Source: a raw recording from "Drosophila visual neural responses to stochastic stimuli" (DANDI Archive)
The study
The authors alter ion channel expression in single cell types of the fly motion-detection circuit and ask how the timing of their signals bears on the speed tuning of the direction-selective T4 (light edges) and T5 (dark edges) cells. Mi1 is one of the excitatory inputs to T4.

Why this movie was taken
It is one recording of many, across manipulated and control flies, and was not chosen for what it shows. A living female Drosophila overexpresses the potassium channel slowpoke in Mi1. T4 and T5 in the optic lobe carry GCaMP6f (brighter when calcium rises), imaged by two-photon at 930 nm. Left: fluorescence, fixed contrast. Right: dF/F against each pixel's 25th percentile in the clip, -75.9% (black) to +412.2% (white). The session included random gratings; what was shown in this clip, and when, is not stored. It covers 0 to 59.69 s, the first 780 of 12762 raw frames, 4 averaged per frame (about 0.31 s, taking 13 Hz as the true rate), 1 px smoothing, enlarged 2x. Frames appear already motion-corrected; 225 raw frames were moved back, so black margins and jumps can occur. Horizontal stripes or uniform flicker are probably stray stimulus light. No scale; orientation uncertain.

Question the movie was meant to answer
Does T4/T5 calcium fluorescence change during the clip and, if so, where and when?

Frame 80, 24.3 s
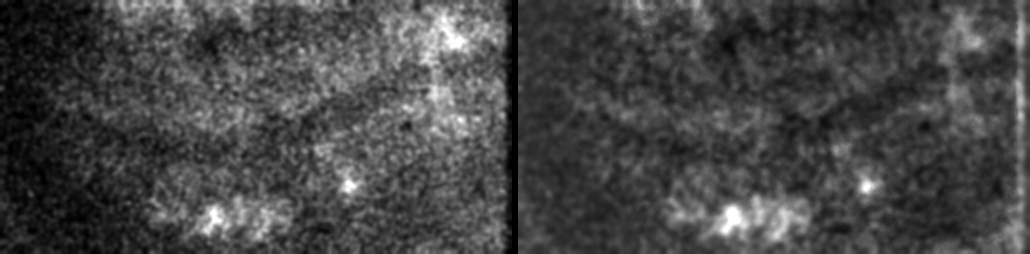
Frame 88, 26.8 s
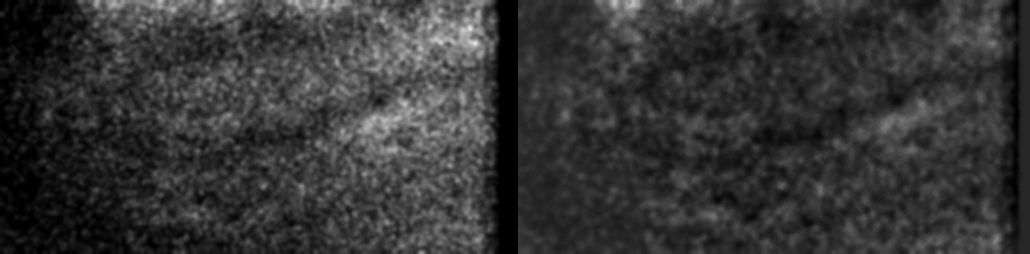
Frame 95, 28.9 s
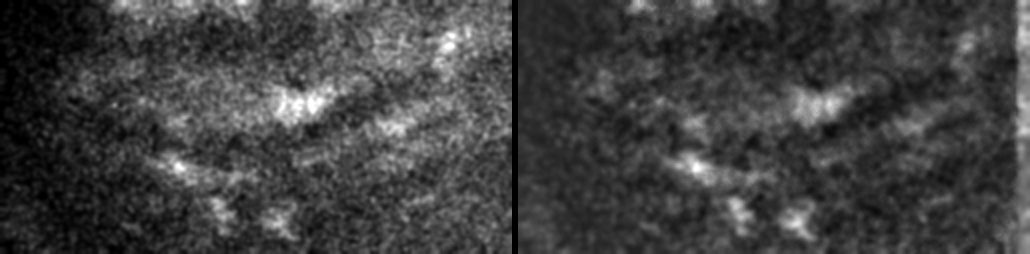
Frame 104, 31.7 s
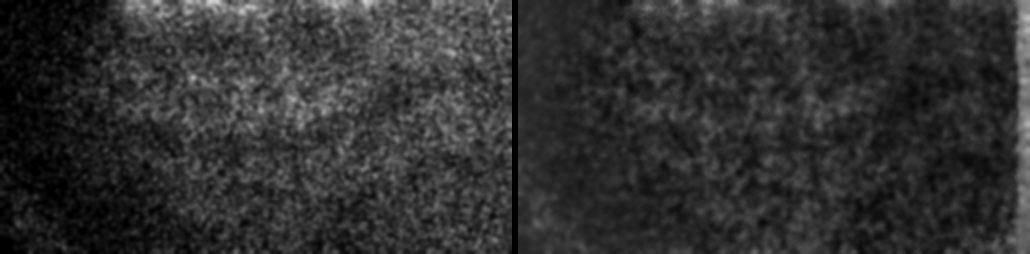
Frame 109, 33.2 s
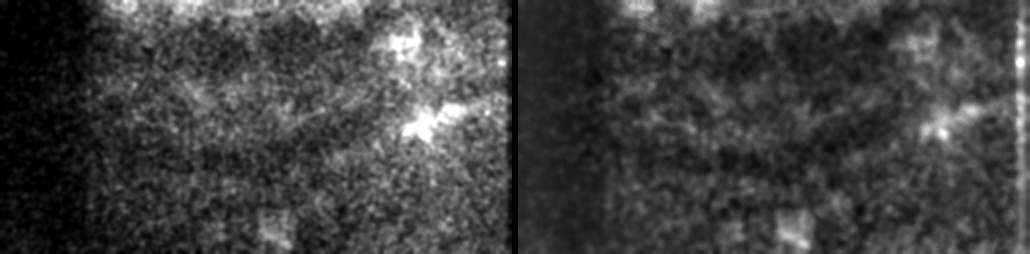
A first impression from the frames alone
Opposite travel directions of calcium use two different neighbouring T4/T5 layers. Seen in frames: at 23.4-26.2 s a beaded bright patch runs away from the weakly labelled side in a layer set back from the gap. At 32.9-35.7 s and 46.2-48.0 s bright stretches run the other way along the gap's thin border. The gap and dense neuropil barely move at 32.9-35.7 s. Established: T4 and T5 axons sort into four direction-tuned lobula plate layers, with opposite horizontal directions in adjacent layers. Inference: the border and the deeper layer are such an opponent pair. The notes report the same split in several other flies. The first sweep, at 11-13 s, is too disturbed by movement to place securely, so the deeper layer has one clean example here.

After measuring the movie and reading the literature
Fly motion layers light up in opposite directions
In the living fly brain, a wave of calcium runs one way along one sheet of motion-sensing nerve endings and, at other moments, the opposite way along the sheet beside it; the same timing appears in six flies and the split between sheets holds in most of them, as the textbook map of motion directions predicts.

T4 and T5 cells send terminals to stacked lobula plate layers, each tuned to one direction of image motion. The first reader saw calcium travel one way along the border of a dark gap and the other way in a layer farther back. The observation holds, with one clean sweep per layer in this movie, and other flies support the reading.

Limits first. With one clean sweep each way, the main movie cannot establish tuning, and a frame-permutation test was not significant (p=0.09 and 0.22). Frames 150-157 move the second way, but the patch lies in the border or middle band, with poorer alignment. Stimulus log, anatomical stack and later raw frames were not available.

After registration and straightening along the gap, frames 78-86 show a far-band patch moving about +19 px per frame; the border has only spots that stay put. At frames 108-118 the border patch moves about -20 px per frame over 195 px while the gap shifts 3 px or less. Four-frame averaging blurs each patch by about one step (20 px of a 37-53 px width) but cannot create a steady march over eight or more displayed frames. Motion correction, the 60 s excerpt and the single optical plane could distort layer placement; they cannot explain the same timetable in six flies.

That timetable is two sweeps one way, then two the other. Defining layers on one pair of sweeps and testing on the other, the expected layer was brighter in 17 of 20 tests: 16 of 16 in four flies, one nearly tied, and 1 of 4 in rec_15983044. Ridge offsets agree in sign in six of six flies, loosely in that one. Against this, whole-image maps did not pair by direction in three flies, and two held-out preferred-layer fits showed no clear sweep. Both control-labelled flies show the split, so slowpoke in Mi1 is not required.

The non-preferred layer, where it responds in the clearer flies, usually follows the same direction weakly. The stimulus sets travel direction; layers differ in strength. A weak bead in the main fly ran against the border sweep (frames 109-113), once in one of six flies, unexplained.

The nearest known paper opened, Haag 2017, states layer 1 is front-to-back and layer 2 back-to-front; a review describes opposite directions in adjacent layers. Nothing of principle is new. Cause, edge polarity and layer names are inference. The source paper was unavailable.

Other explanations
1. Brain motion or image shift (<3%): the border patch crosses about 195 px while the gap moves 3 px or less; sweeps also appear in recordings with little or no motion correction.
2. One layer at two depths as the brain moves (about 5% as a full account): with n=1 clean sweep per layer the main movie alone cannot exclude it; the held-out split in four other flies, including rec_15982890 with no large corrections, argues against.
3. Spontaneous waves (<2%): same times in six flies.
4. Stray stimulus light (<2%): signal confined to curved layers.
5. Effect of slowpoke in Mi1: the split occurs in both control-labelled flies (15982879, 15982890), so it is not required; effects on strength or speed untested.
6. Light/dark edge or T4/T5 split in place of direction (about 5%): held-out tests cross the two sweeps of each direction, and 17 of 20 follow direction; map correlations pair by direction clearly in 15982809, 15982985 and 15982879, not in main, 15982890 or 15983044.
7. For the counter-moving bead: passing neurites, another stimulus element, or chance separate spots. Unresolved; 1 of 6 flies.

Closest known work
NEAREST, opened by passages: PMC5582866 (Haag 2017). Same: T4/T5 project to four lobula plate layers by preferred direction, layer 1 front-to-back and layer 2 back-to-front; direction selectivity about 0.8 in every layer, also with ON and OFF edges. Differs: the passages read do not show a travelling patch. Left as new: nothing of principle, only another display of it.
PMC7069908 (review, opened by passages): one direction per layer by calcium imaging (citing Maisak 2013, which I did not open), adjacent layers opposite. PMC5047565 (opened by passages): two-photon maps of four direction regions with gratings; not wave travel. PMC13211874 (opened by passages): T4/T5 GCaMP6f sorted by layers A-D; different question. PMC6797552 (opened by passages): second chiasm wiring; medulla-lobula plate axons do not cross; bears only on the counter-moving bead.

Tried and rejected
Frame-permutation index: not significant, weak. Rigid registration of frames 148-164: failed; a gap fit then supported direction and border-to-middle depth only. Thresholded-mask offset: contaminated by other neuropil and wrong in sign for rec_15983044; replaced after seeing that result by column ridge offsets, so the ridge measure is not an independent test. Chiasm account of the counter-moving bead: not supported. First + sweep of the main movie, 11-15 s: too disturbed to place.

